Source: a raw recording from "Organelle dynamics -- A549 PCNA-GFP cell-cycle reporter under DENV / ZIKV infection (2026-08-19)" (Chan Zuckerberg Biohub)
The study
Live A549 human lung adenocarcinoma cells, endogenously tagged with PCNA-GFP, were left uninfected (well B2) or infected with dengue (B3) or Zika virus (B4) at MOI 5, with 25 fields per condition and 70,000 cells seeded per well. They were imaged in 3D on a combined label-free and light-sheet microscope. The collection allows organelle and cell-cycle behaviour to be compared between conditions.

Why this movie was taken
It is one Zika field of many, not chosen for what it shows, and may be uneventful. Left: PCNA-GFP fluorescence (white), a cell-cycle reporter marking DNA replication foci in S phase. Right: label-free phase of the same field, one plane. 67 frames, 30 min apart, 5 to 38 h after infection; 0.227 µm per pixel. Fluorescence is a projection that may not span the whole cell depth, reduced in size, at gamma 0.55 with fixed contrast; the brightest parts can saturate. Bleaching, drift and focus are uncorrected. No channel reports which cells are infected. Fields of one well can overlap, so they are not independent replicates.

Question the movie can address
Do PCNA pattern and brightness, cell division, cell shape or cell number change over time in the Zika-exposed well, and how does this compare with uninfected and dengue fields?

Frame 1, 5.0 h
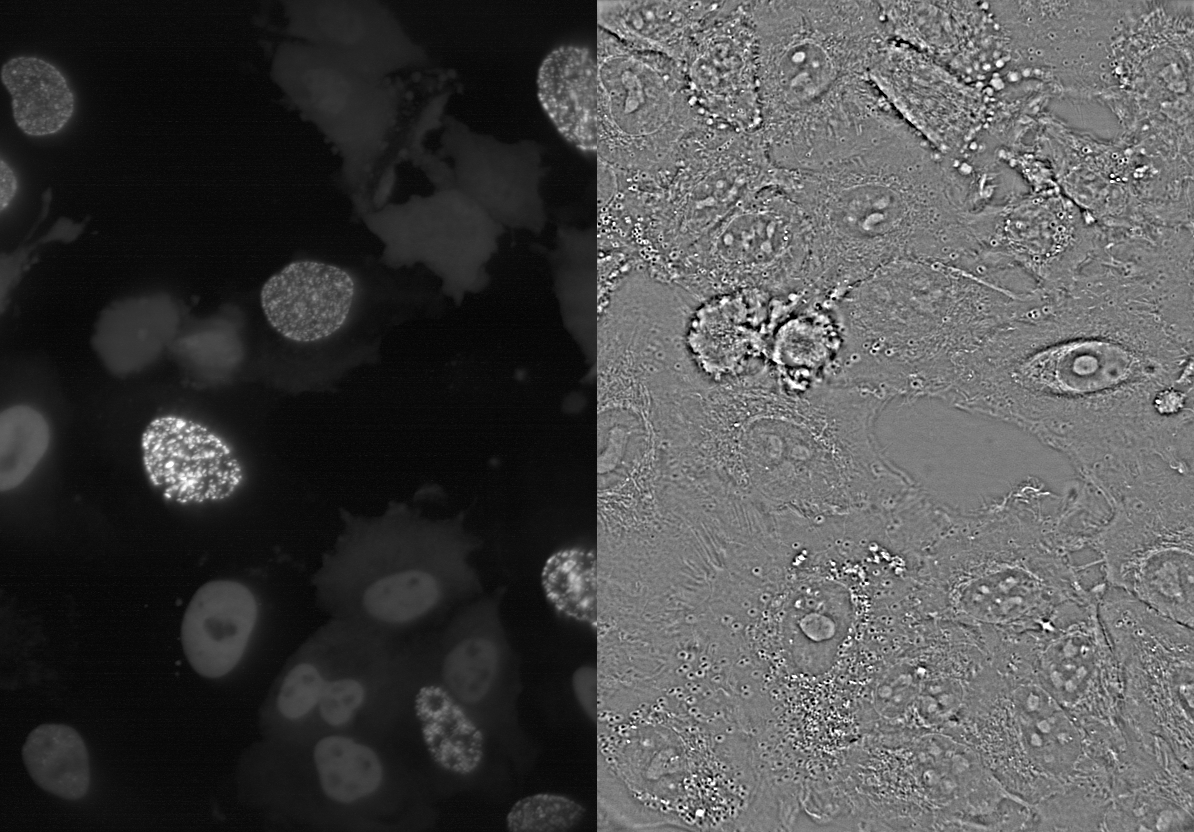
These A549 lung carcinoma cells carry PCNA-GFP, a fusion to the sliding clamp that holds polymerases on DNA, so its distribution reports each nucleus's replication state. Clamps gather at replication sites in S phase, while unloaded PCNA is diffuse and largely excluded from nucleoli; in mitosis it normally spreads through the cell. Zika is a positive-strand RNA virus that copies itself on remodelled ER in the cytoplasm, so the experiment asks whether infection indirectly alters replication, division or survival. Nothing here identifies infected cells, although MOI 5 should reach most of them.

At 5 h the population is spread, attached and asynchronous. Several nuclei are in S phase: some have dense fine foci, consistent with early S, while the brightest, in the close-up, has larger, more intense foci, suggesting a later stage. Others are smooth with dark nucleoli, so they are in G1 or G2, which one frame cannot separate. Two adjoining rounded cells hold dim PCNA without a clear nucleus; they may be finishing division, or be stressed or dying. Several flat cells also have weak PCNA throughout, possibly from low expression or lost nuclear retention. Phase resolves nucleoli and cytoplasmic granules, but no feature can yet be attributed to Zika.

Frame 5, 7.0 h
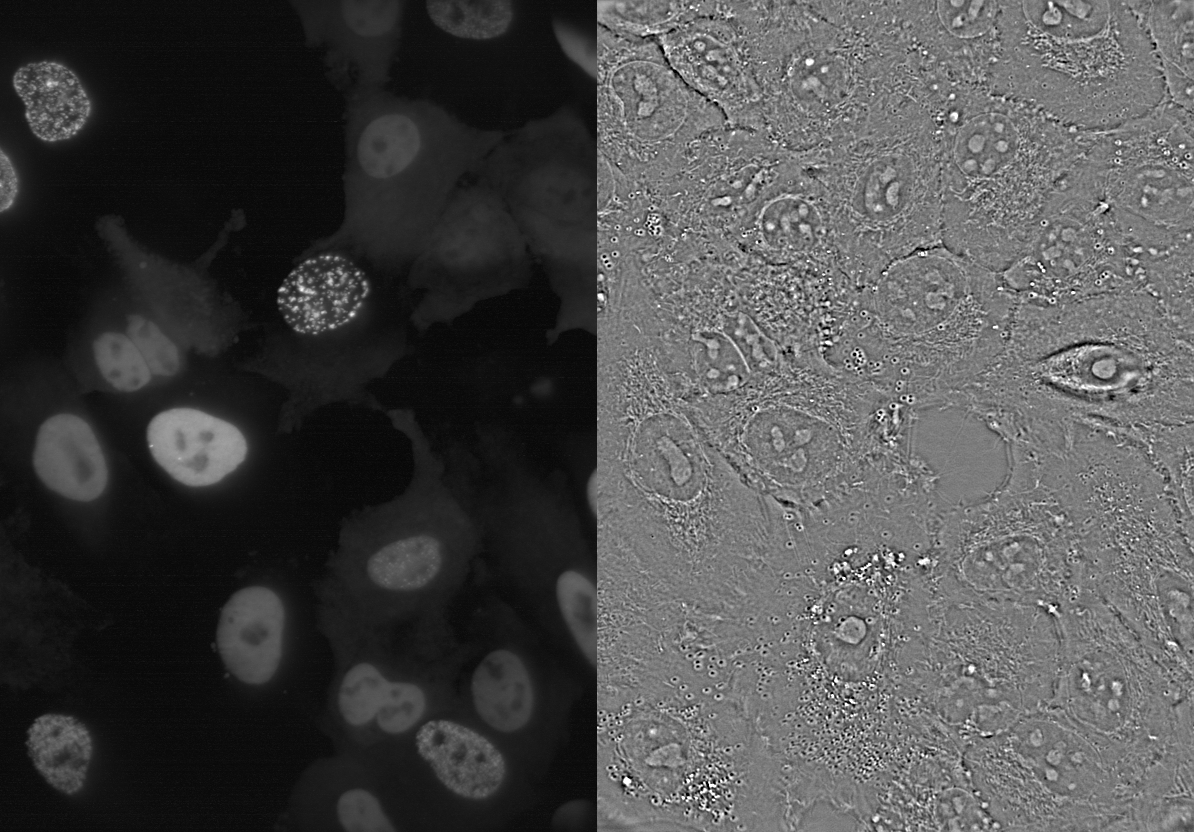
Replication is still moving forward at both ends of S phase. The brightest nucleus finishes S: its PCNA foci coarsen through 6.0 h, only a few dots remain at 6.5 h, and by 7.0 h the signal is almost smooth around dark nucleoli. The last clamps have probably been unloaded as replication ends, releasing PCNA into the nucleoplasm as the cell enters G2. The nucleus just above it trades fine foci for fewer, brighter ones, consistent with progress toward later S. A flat cell below, smooth at 6.0 h, develops fine foci by 7.0 h, suggesting S entry.

The two rounded bodies respread by 6.0 h and form adjoining nuclei with visible nucleoli, favouring the end of mitosis over death; whether cytokinesis separated them is unclear. A dim flat cell farther up also gains nuclear PCNA, so its earlier weak signal may reflect early G1 after division, not lost retention. Thus Zika exposure has not blocked these transitions by 7 h, though infection of individual cells is unknown.

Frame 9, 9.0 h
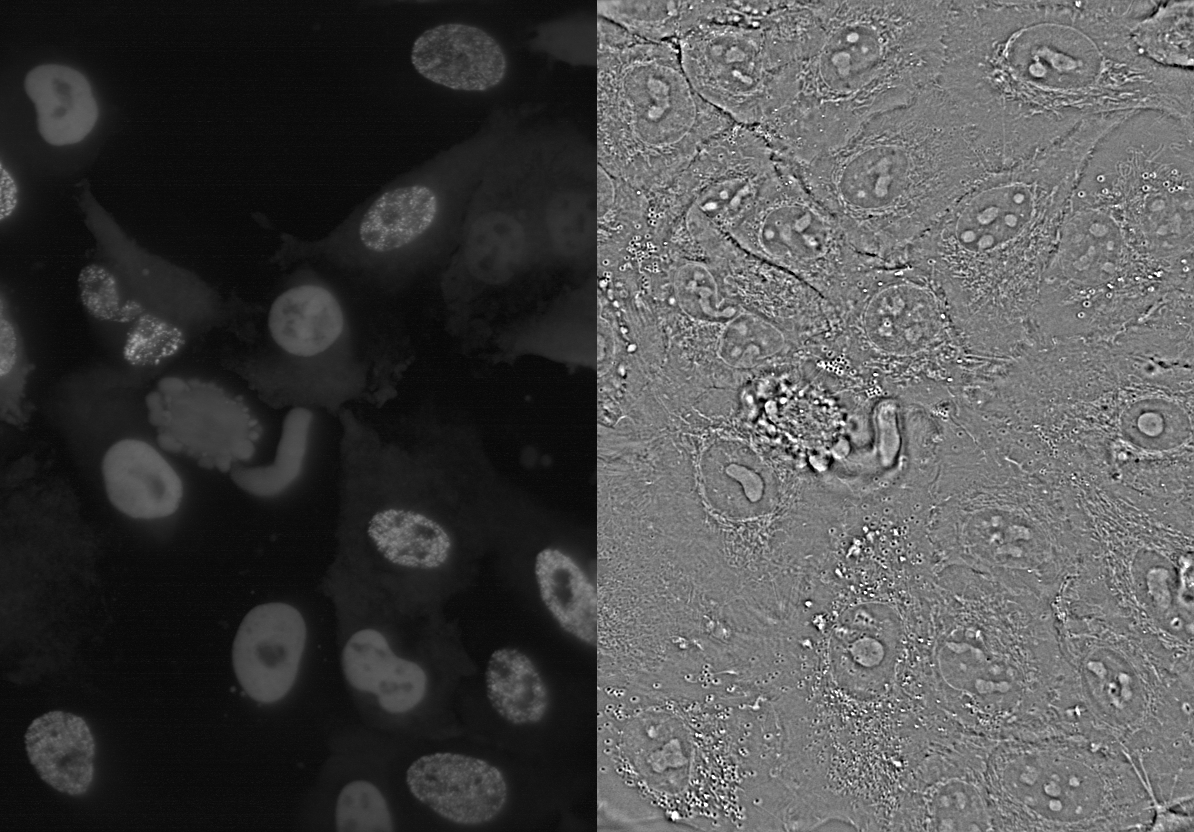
The brightest cell, which had just finished S, now appears to leave G2. Its nucleus stays intact and smooth to 8.0 h, then by 8.5 h PCNA fills an angular, retracting cell with no nuclear boundary in either channel, as expected when the envelope breaks down at mitosis. By 9.0 h it is a compact, blebbing body beside a smooth, curved extension. Blebbing can accompany mitotic rounding or exit, but this could also be abnormal division or death, which only its later fate can settle. An interval of about 1.5 h from last foci to dispersal would be short for G2.

Two other nuclei complete S: the one just above this cell drops from many foci to a few large ones at 7.5 h and none by 8.0 h, and the bean-shaped nucleus loses its coarse foci by 8.5 h. Conversely, at least four smooth nuclei gain fine foci, including the adjoining nuclei beside the blebbing cell, consistent with S entry. Replication therefore both starts and ends normally at 9 h in this Zika-exposed field.

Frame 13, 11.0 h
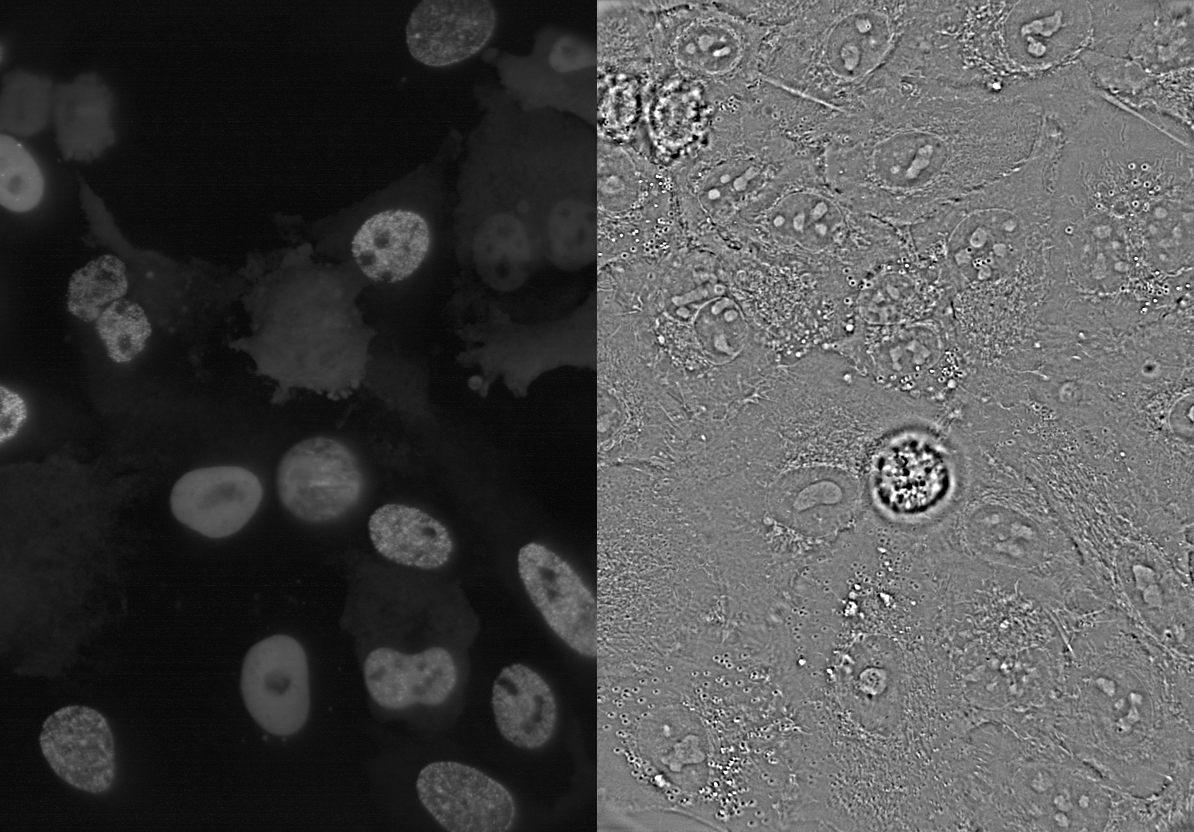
Two more cells pass from G2 through mitosis. The round nucleus just above the blebbing cell loses its boundary by 9.5 h, as PCNA fills a retracted, spindle-shaped cell. Two blebbing daughters stand apart at 10.0 h, and by 11.0 h they have flattened side by side, with phase resolving two nuclei and nucleoli while PCNA stays weak and diffuse. The former bean-shaped nucleus rounds up at 10.5 h and has become two bodies by 11.0 h. Both entered mitosis about 2–2.5 h after their last replication foci, so the first cell's interval of about 1.5 h was only a little shorter and need not mark an abnormal G2.

That first cell does not recover like these. It forms two blebbing lobes and sheds a fragment at 9.5 h, is one lumpy mass at 10.0 h, and ends as a coarsely granular sphere. The brief two-lobed stage suggests a cleavage that failed and regressed, though death is also likely; no cause, viral or otherwise, is shown.

Meanwhile a nucleus at the field edge finishes S, its large foci almost gone by 11.0 h.

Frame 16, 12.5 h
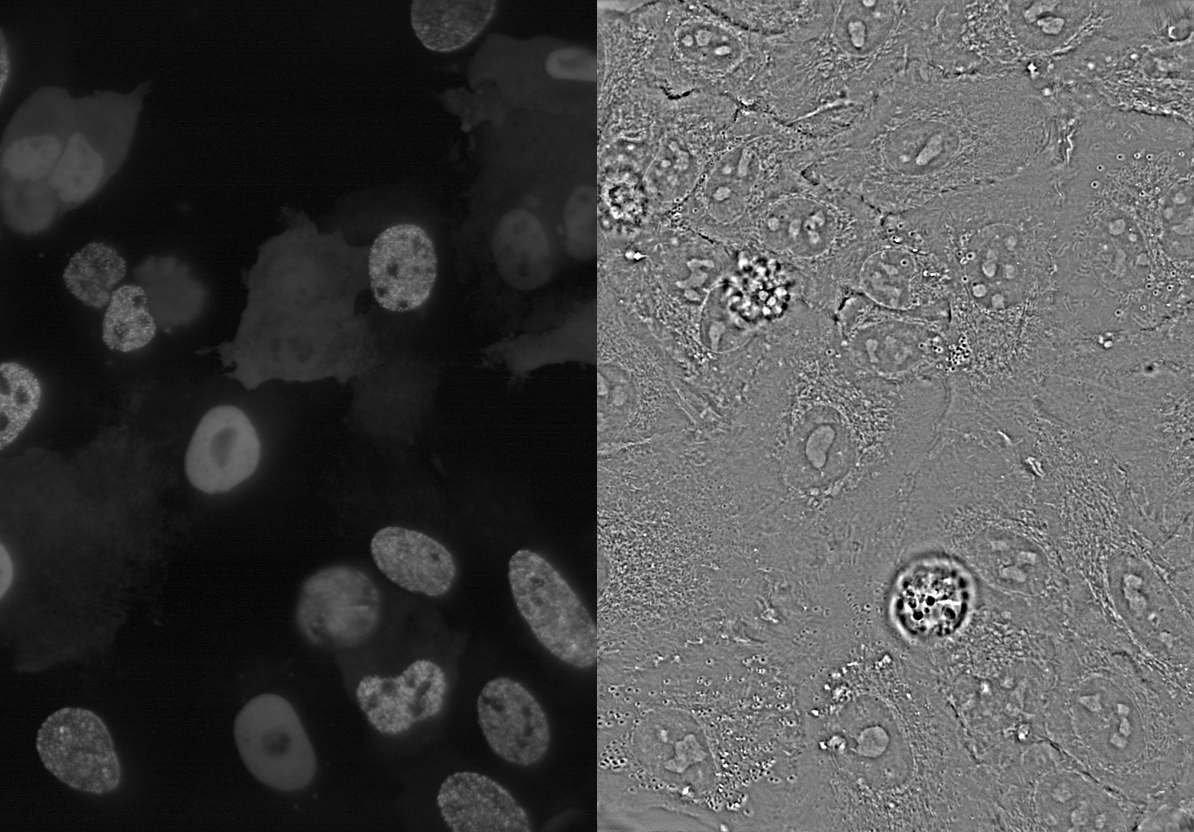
One division now completes while other cells round up. The former bean-shaped nucleus's daughters are still blebbing at 11.0 h, respread by 11.5 h and by 12.0 h concentrate PCNA in two adjoining nuclei, so envelopes have re-formed and nuclear import has resumed. The other recent pair stays flat with weak, diffuse PCNA, so nuclear recovery differs between divisions. At the field edge, a smooth nucleus still intact at 12.0 h is replaced at 12.5 h by a dimmer round, granular cell, probably the same cell entering mitosis.

The thin, PCNA-poor cell beside the adjoining S-phase nuclei retracts between 11.5 and 12.0 h into a coarsely blebbing body. This could be mitosis or death. The earlier granular sphere has not respread about 4 h after losing its nuclear boundary, and it moves over its neighbours, so it is loosely attached. It retains PCNA, so it has not emptied; death or mitotic arrest both fit.

The lobed nucleus's foci sharpen by 11.5 h and persist, consistent with active replication.

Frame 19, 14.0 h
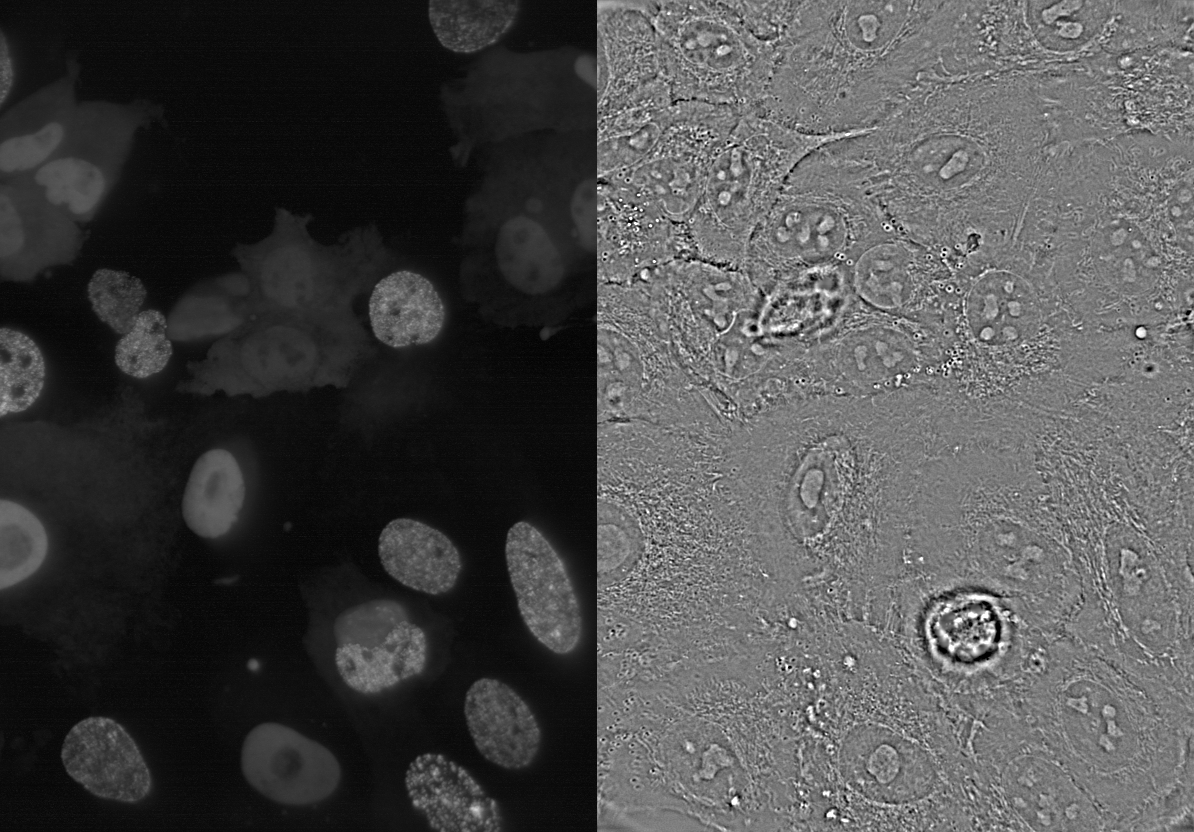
Division and S phase both continue. The field-edge cell that rounded at 12.5 h flattens again by 13.0 h, and by 14.0 h a dim nucleus lies at its place. This fits rapid mitotic exit, though a sister could be out of view. The body beside the paired S-phase nuclei stops blebbing and elongates by 13.5–14.0 h, so mitosis or transient rounding now seems likelier than death, but I cannot see two daughters. The slow pair from the earlier division finally shows faint nuclear outlines, suggesting delayed nuclear recovery of PCNA.

The granular sphere remains rounded about 5.5 h after losing its nuclear boundary, favouring death or prolonged arrest. It presses against the lobed nucleus, which curves around it while keeping its foci. The neighbour may be engulfing it, as epithelial cells can do with dying cells, but simple overlap is equally possible.

A nucleus at the lower edge gains larger, brighter foci, consistent with later S phase.

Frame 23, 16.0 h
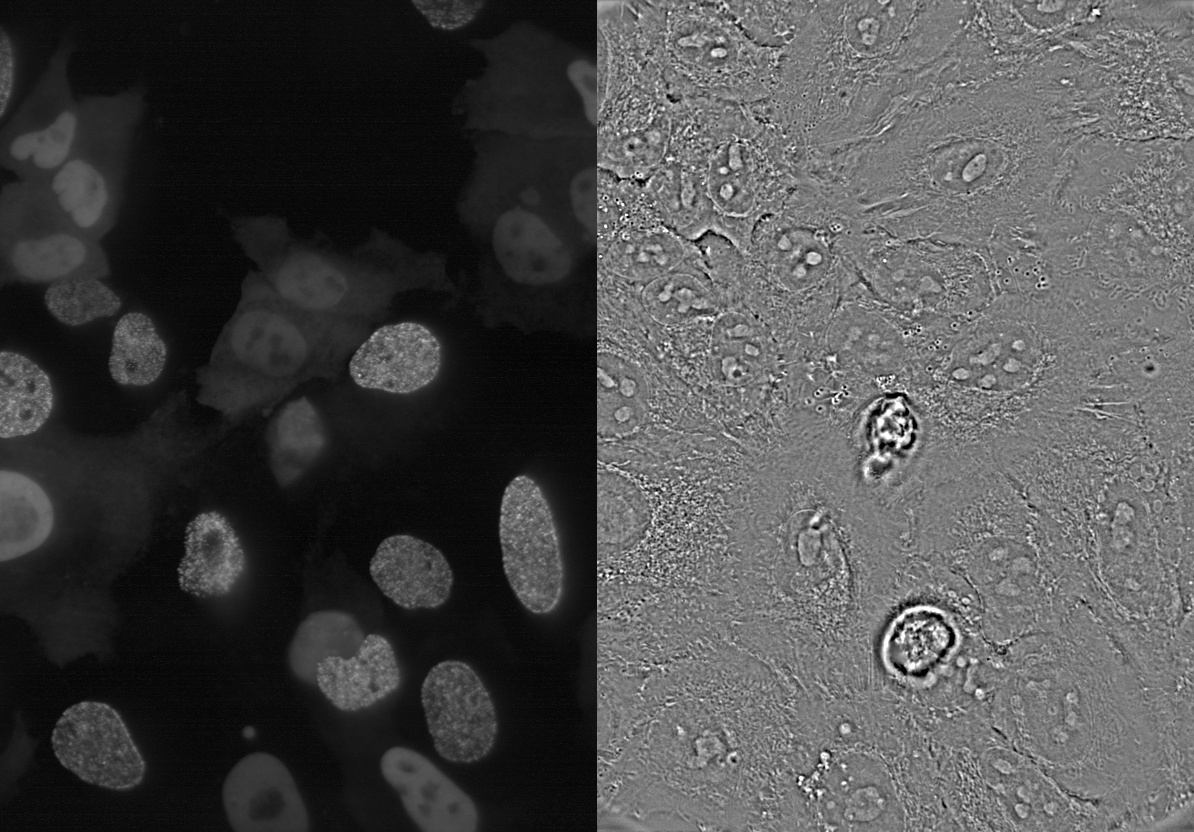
One cell finishes S phase abruptly while another suddenly recruits PCNA. In the lower-edge nucleus, large foci are still bright at 14.5 h but nearly gone by 15.0 h, leaving smooth nucleoplasm around dark nucleoli, so its last clamps were probably unloaded as it entered G2.

The smooth oval nucleus is more striking. It is dented as the retracted cell moves against it at 14.5 h, gains a few foci along one edge at 15.0 h, fills with coarse foci by 15.5 h and still has them, with a bumpy outline, at 16.0 h. S entry is the likeliest reading, because an uninfected nucleus in the same experiment also passes from a few dots to coarse foci throughout within about an hour. Stress or DNA repair remains possible, and the contact may be coincidental.

The retracted cell stays compact about 4 h after rounding and forms no daughters, so my earlier preference for mitosis or transient rounding weakens and injury or death regains weight. The slow post-mitotic pair now shows clearer nuclear PCNA and nucleoli, confirming delayed recovery. The granular sphere persists.

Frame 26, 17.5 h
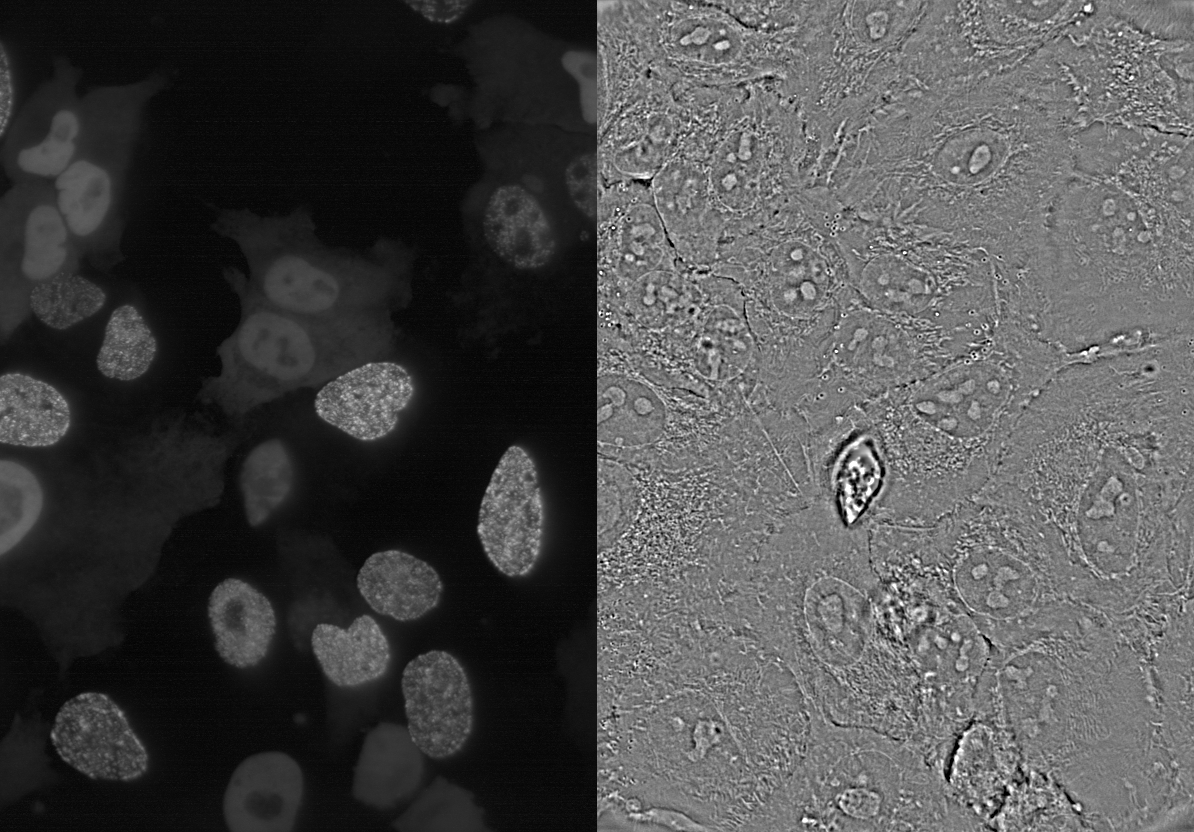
The long-arrested granular sphere breaks down, while another cell divides. At 16.5 h the sphere throws out several large, smooth lobes filled with PCNA. By 17.0 h its refractile rim and most of its PCNA are gone, and granular material remains beside the lobed nucleus. Membrane rupture and protein leakage probably explain so fast a loss, though abrupt respreading after mitotic arrest could also thin the signal. The lobed nucleus survives with its foci, and its indentation persists.

The lower-edge nucleus that probably finished S by 15.0 h stays intact to 16.5 h. At 17.0 h PCNA fills a retracted cell anchored by retraction fibres, and by 17.5 h it has become two adjoining bodies, again about 2 h after S.

A smooth nucleus in the upper flat cell gains foci from 16.5 h, as does its edge neighbour, consistent with S entry. The oval nucleus's coarse foci become finer and its outline smooths, so S phase or resolving stress both fit. The retracted cell remains compact, without daughters, about 5.5 h after rounding.

